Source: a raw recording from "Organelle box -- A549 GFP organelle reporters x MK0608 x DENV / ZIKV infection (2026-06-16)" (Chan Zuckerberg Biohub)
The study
Live A549 human lung adenocarcinoma cells, each well with one GFP organelle marker and one mCherry virus reporter, are filmed with or without dengue or Zika infection, and with MK-0608 (an inhibitor of viral genome replication) or DMSO vehicle.

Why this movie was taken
It is one of 16 fields of the dengue plus 30 uM MK-0608 condition with this marker; companion wells are dengue with DMSO, uninfected with DMSO and uninfected with MK-0608. Top left: GFP-TOMM20 (mitochondrial outer membrane), a maximum projection that may miss part of the cells' depth. Top right: label-free phase, one plane. Bottom left: mCherry pAL40 dengue sensor; from general knowledge, not the record, such sensors are anchored in the ER and designed to enter the nucleus when cut by viral protease. Bottom right: merge, GFP green, mCherry magenta. Spinning-disk confocal, 0.353 µm per pixel. Four frames, 0, 6, 12 and 18 h after the first; filming began a few hours after virus was added, dose not given. Cells can move, divide or detach unseen between frames. Gamma 0.7, fixed contrast; bright parts can saturate; no bleaching, drift or focus correction.

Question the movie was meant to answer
In dengue-exposed cells given MK-0608, do the sensor's location and brightness, the mitochondria, or cell number and shape change over 18 h, and in which cells?

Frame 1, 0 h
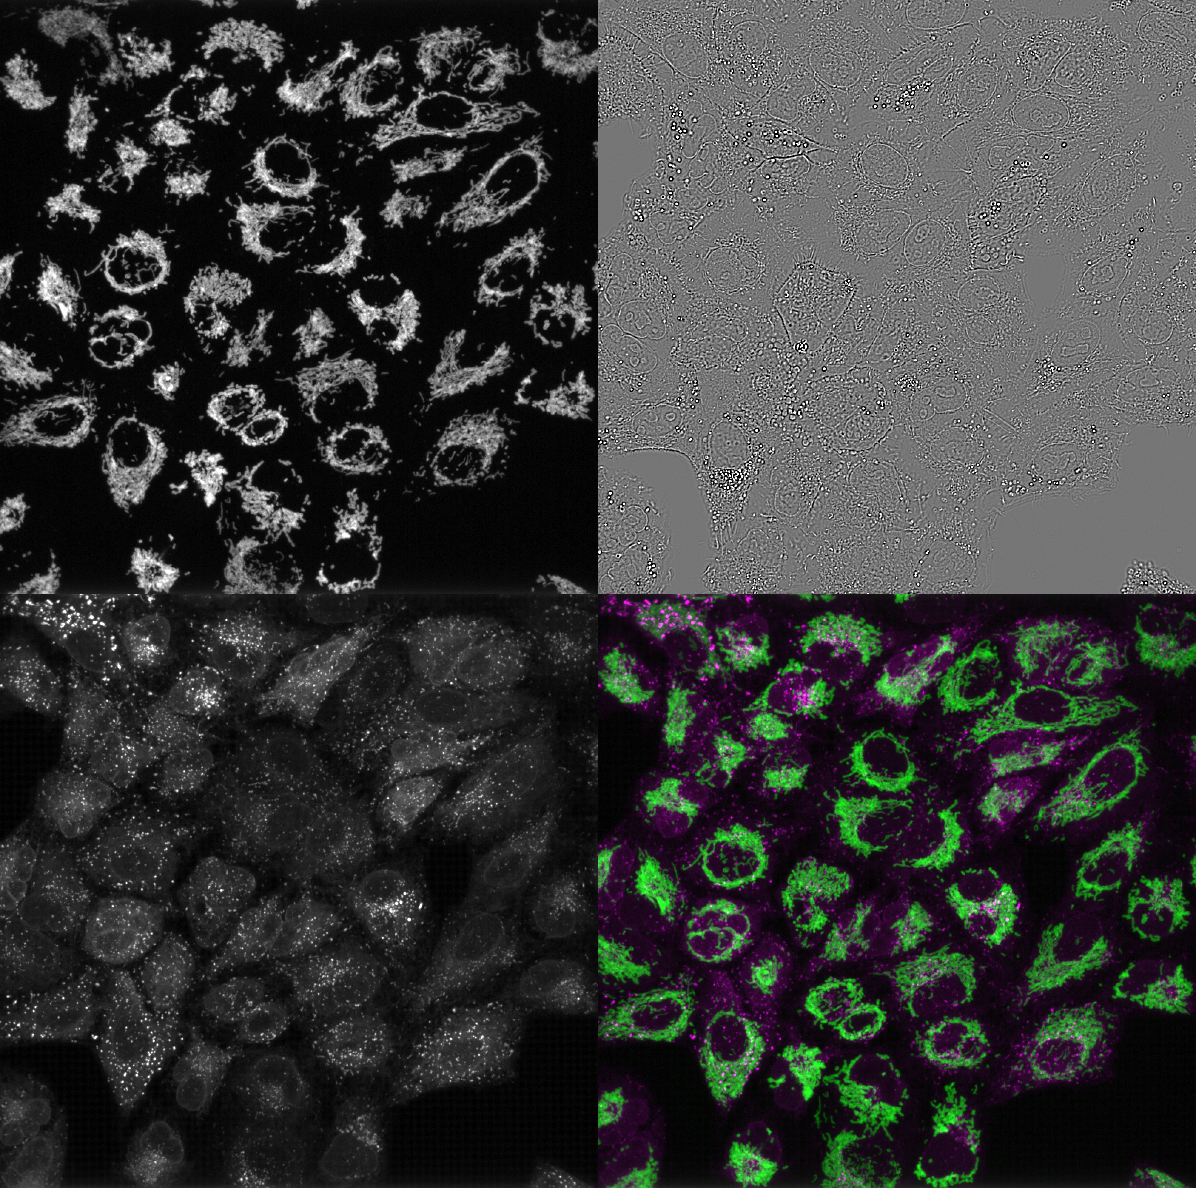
These A549 lung epithelial cells form a loose, gapped sheet, and each could host dengue virus. Dengue's RNA genome is translated at the ER, where the NS2B-NS3 protease cuts the viral polyprotein, and the polymerase NS5 then copies the genome on remodelled ER membrane. MK-0608, a nucleoside analogue, should block that copying but not entry or first translation, so a little protease could still form from incoming genomes. The sensor tests whether enough accumulates to free mCherry into the nucleus, while TOMM20 reports on mitochondria, which dengue is known from other work to elongate or fragment, depending on the system.

At this point, a few hours after virus addition, the cells show no clear sign of productive infection. Most hold the sensor in a diffuse cytoplasmic pool, with faint nuclear rims that fit ER anchoring and no nuclei standing out as strongly filled. Expression varies between cells, and the bright puncta are probably reporter in lysosomes or aggregates rather than cleavage. Mitochondria form dense, mostly tubular networks beside or around nuclei, with shorter pieces in some cells. The cells are spread and attached, several with refractile granules, probably lipid droplets or vesicles. One frame cannot identify which cells virus has entered.

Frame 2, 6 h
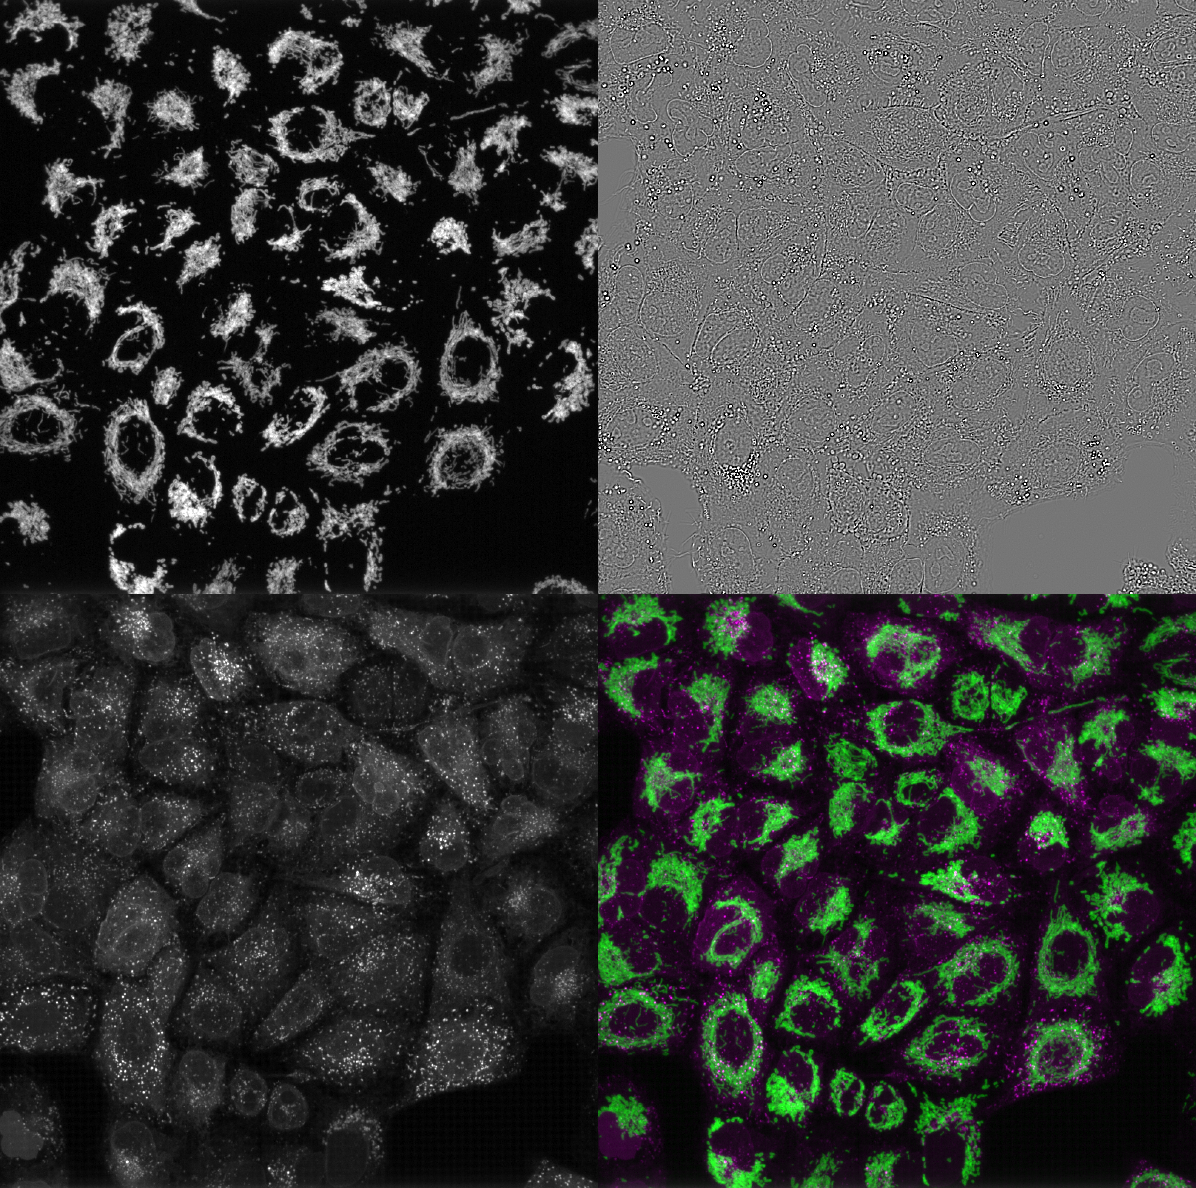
The cells are still growing and moving, and the drug-treated sheet shows no widespread sign of viral protease activity. They have spread into the gap on the right of the sheet and partly into the one at lower left. Two close pairs of small cells with compact nuclei, one near the top and one near the lower edge, are probably recent daughters, though no mitosis was caught.

In most cells the sensor remains cytoplasmic and punctate. The exception is a cell at the lower left edge, whose nucleus now appears evenly filled with mCherry. That is the pattern expected if protease had released the reporter, perhaps made from incoming genomes or from replication that escaped MK-0608. Host cleavage is the less likely cause, because nuclei in uninfected wells, with or without the drug, do not fill this way; the infected vehicle well has many more filled nuclei by now, about 17 of 42 in one field. One cell is still thin evidence for when the response begins under the drug.

Many cells keep tubular mitochondria around the nucleus, but several in the centre and lower part of the sheet hold shorter, rounder pieces. Uninfected cells show the same mixture, so these shapes do not mark infection.

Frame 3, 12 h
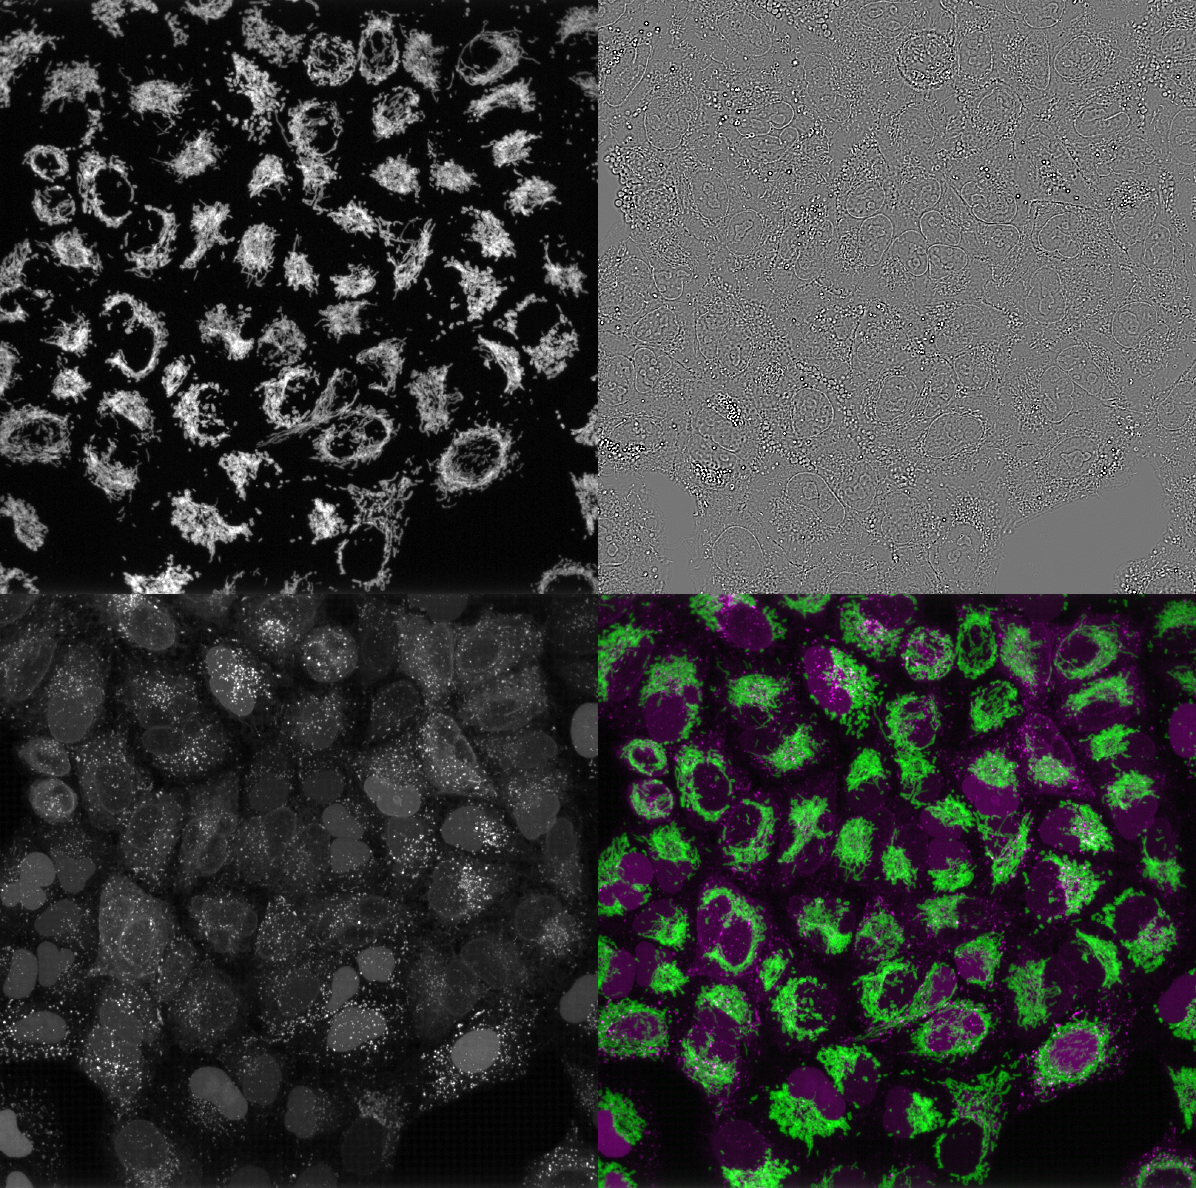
The sensor is now moving into nuclei across much of the sheet, so the single candidate at 6 h looks like the forerunner of a wider response. About a third of nuclei (roughly 23 of 65) are evenly filled with mCherry, most strongly along the left and lower edges and in scattered cells of the centre and right. The large cell beside the lower right gap had a nucleus no brighter than its cytoplasm at 6 h; its nuclear signal has since about tripled and far exceeds the cytoplasm. Its cytoplasmic puncta remain, as expected if they are lysosomal or aggregated reporter. Neighbours with little nuclear signal argue against a uniform imaging effect.

Viral protease is the probable cause, because uninfected cells with or without the drug show no such filling at this time. In other work a similar ER-anchored reporter entered nuclei from about 8 h after dengue infection, but not with catalytically dead protease (PMC9640912). The vehicle-treated infected well is further ahead, with about three quarters of nuclei filled in one field, so MK-0608 probably slows the response without stopping it. Incomplete inhibition is plausible, since 30 µM is only a few times the 5 to 15 µM that halves flavivirus replication in other assays (PMC4862633); translation of incoming genomes may also contribute.

Mitochondria do not track the sensor: that large cell keeps a tubular ring, while shorter pieces persist elsewhere. A small pair at the left edge is probably recent daughters, a rounded cell near the top may be in mitosis, and no widespread loss is evident.

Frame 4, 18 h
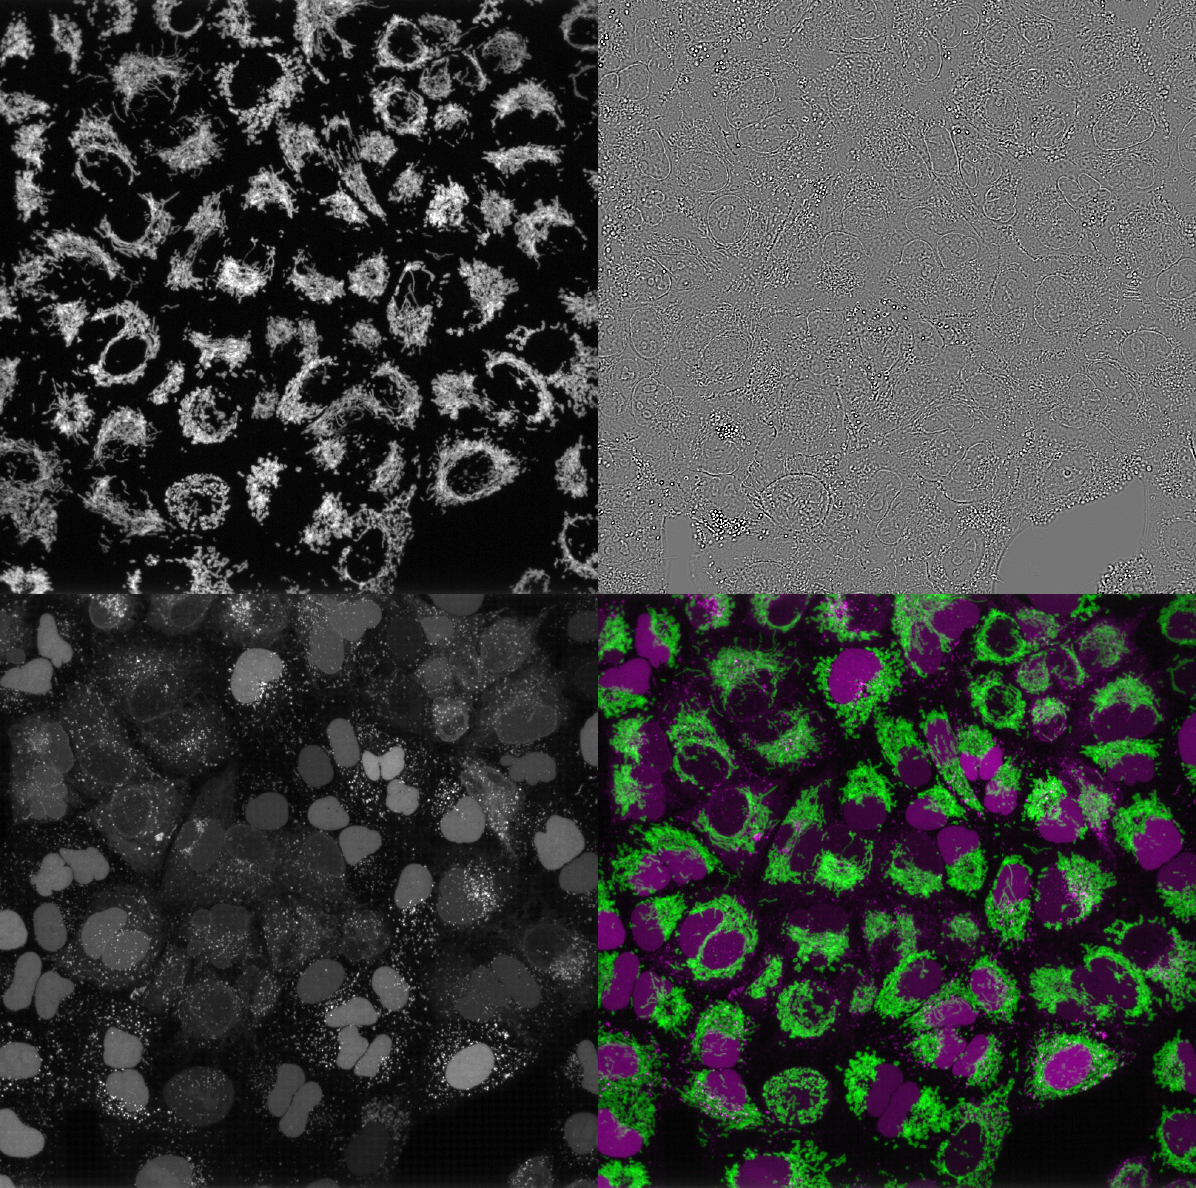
Free mCherry has kept building up in nuclei, so the response first clear at 12 h is both wider and stronger. About two thirds of nuclei (roughly 52 of 79) are now evenly filled and stand out against dim cytoplasm, and the typical filled nucleus is about half again as bright. Patches at upper left, centre-left and upper right still hold diffuse cytoplasmic sensor. Uninfected wells, with or without MK-0608, still show no such nuclei, so viral protease remains the likely cause. The vehicle-treated infected field had passed this level by 12 h, which suggests the drug delays cleavage by roughly 6 h and does not prevent it.

Released reporter probably persists, so a filled nucleus records past as well as current cleavage. Several filled nuclei lie in closely matched pairs, as if daughters inherited it, so division could add positive nuclei without new infection.

A rounded cell near the lower edge has scattered short mitochondria and is probably mitotic. Its smooth sensor fills the whole cell, including the central space where chromosomes should lie. Mitotic cells in uninfected wells mostly keep sensor out of that space, so this cell may hold released reporter dispersed when the nuclear envelope broke down; it cannot be called negative. The large positive cell by the lower right gap keeps its mitochondrial ring, while another near the right-centre has clumped ones. The lower left gap has nearly closed, with no widespread cell loss.

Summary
Dengue translates its genome at the ER, where NS2B-NS3 protease cuts the polyprotein. MK-0608 should block genome copying, but not translation of incoming RNA. The sensor should release mCherry into the nucleus when cleaved. At 0 h these A549 cells held it as cytoplasmic haze and puncta, without strongly filled nuclei. By 6 h one cell at the lower left edge had a filled nucleus. By 12 h about a third of nuclei were filled (roughly 23 of 65), and by 18 h about two thirds (52 of 79), many brighter and with dim surrounding cytoplasm. Other cells still held diffuse sensor.

Cleavage by viral protease is the likely explanation, because uninfected wells, with or without MK-0608, show no comparable filling over the same 18 h. The protease could come from incomplete inhibition by MK-0608 or from translation of incoming genomes. The cells meanwhile spread into gaps and probably divided, since close pairs of small cells appeared. Their mitochondria stayed mostly tubular, with shorter pieces in some cells, as in uninfected wells, and no shared change marked the sensor-positive ones.

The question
The sensor's location clearly changes: one candidate cell at 6 h, many by 12 h, more and brighter by 18 h, in scattered cells and clusters, while patches at upper left, centre-left and upper right stay largely cytoplasmic. Mitochondria vary at every time but do not separate positive from negative cells: the large positive cell by the lower right gap keeps a ring of them at 12 and 18 h. Cells stay spread, gaps shrink and no widespread loss appears, although unseen divisions and movement prevent exact tracking. Compared with the companion wells, the change depends on virus and comes later under the drug: an infected vehicle field had about 40% filled nuclei at 6 h and nearly 80% at 12 h. MK-0608 therefore seems to delay cleavage by roughly 6 h, and a second drug-treated field is similarly late. With one well per condition and one vehicle field compared, the size of the delay is uncertain, and the sensor does not measure viral RNA or virus yield.

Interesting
1. Positive nuclei often sit in closely matched pairs or small groups, and by 18 h they neighbour one another more often than chance would give; at 12 h this is only a tendency. Daughters may inherit released mCherry, a cell may be binucleate or fused, or infection may be locally clustered. Filming every 10 minutes with a membrane marker would separate these.

2. Bright puncta persist beside filled nuclei, including in the large cell by the lower right gap, and are equally common in uninfected cells. One sensor pool is probably inaccessible to protease, in lysosomes or aggregates. I am confident the puncta do not report infection, less so about their identity. LAMP1 staining and a cleavage-site mutant sensor would test it.

3. Strongly positive cells lie near cells that stay negative at 18 h. They may differ in virus uptake, drug activation, sensor expression or ancestry. The difference is clear, the reason a guess. Staining the same field for NS3 and double-stranded RNA, with lineage tracking and a cleavage-site mutant sensor, would help distinguish these and show whether negative cells are uninfected.

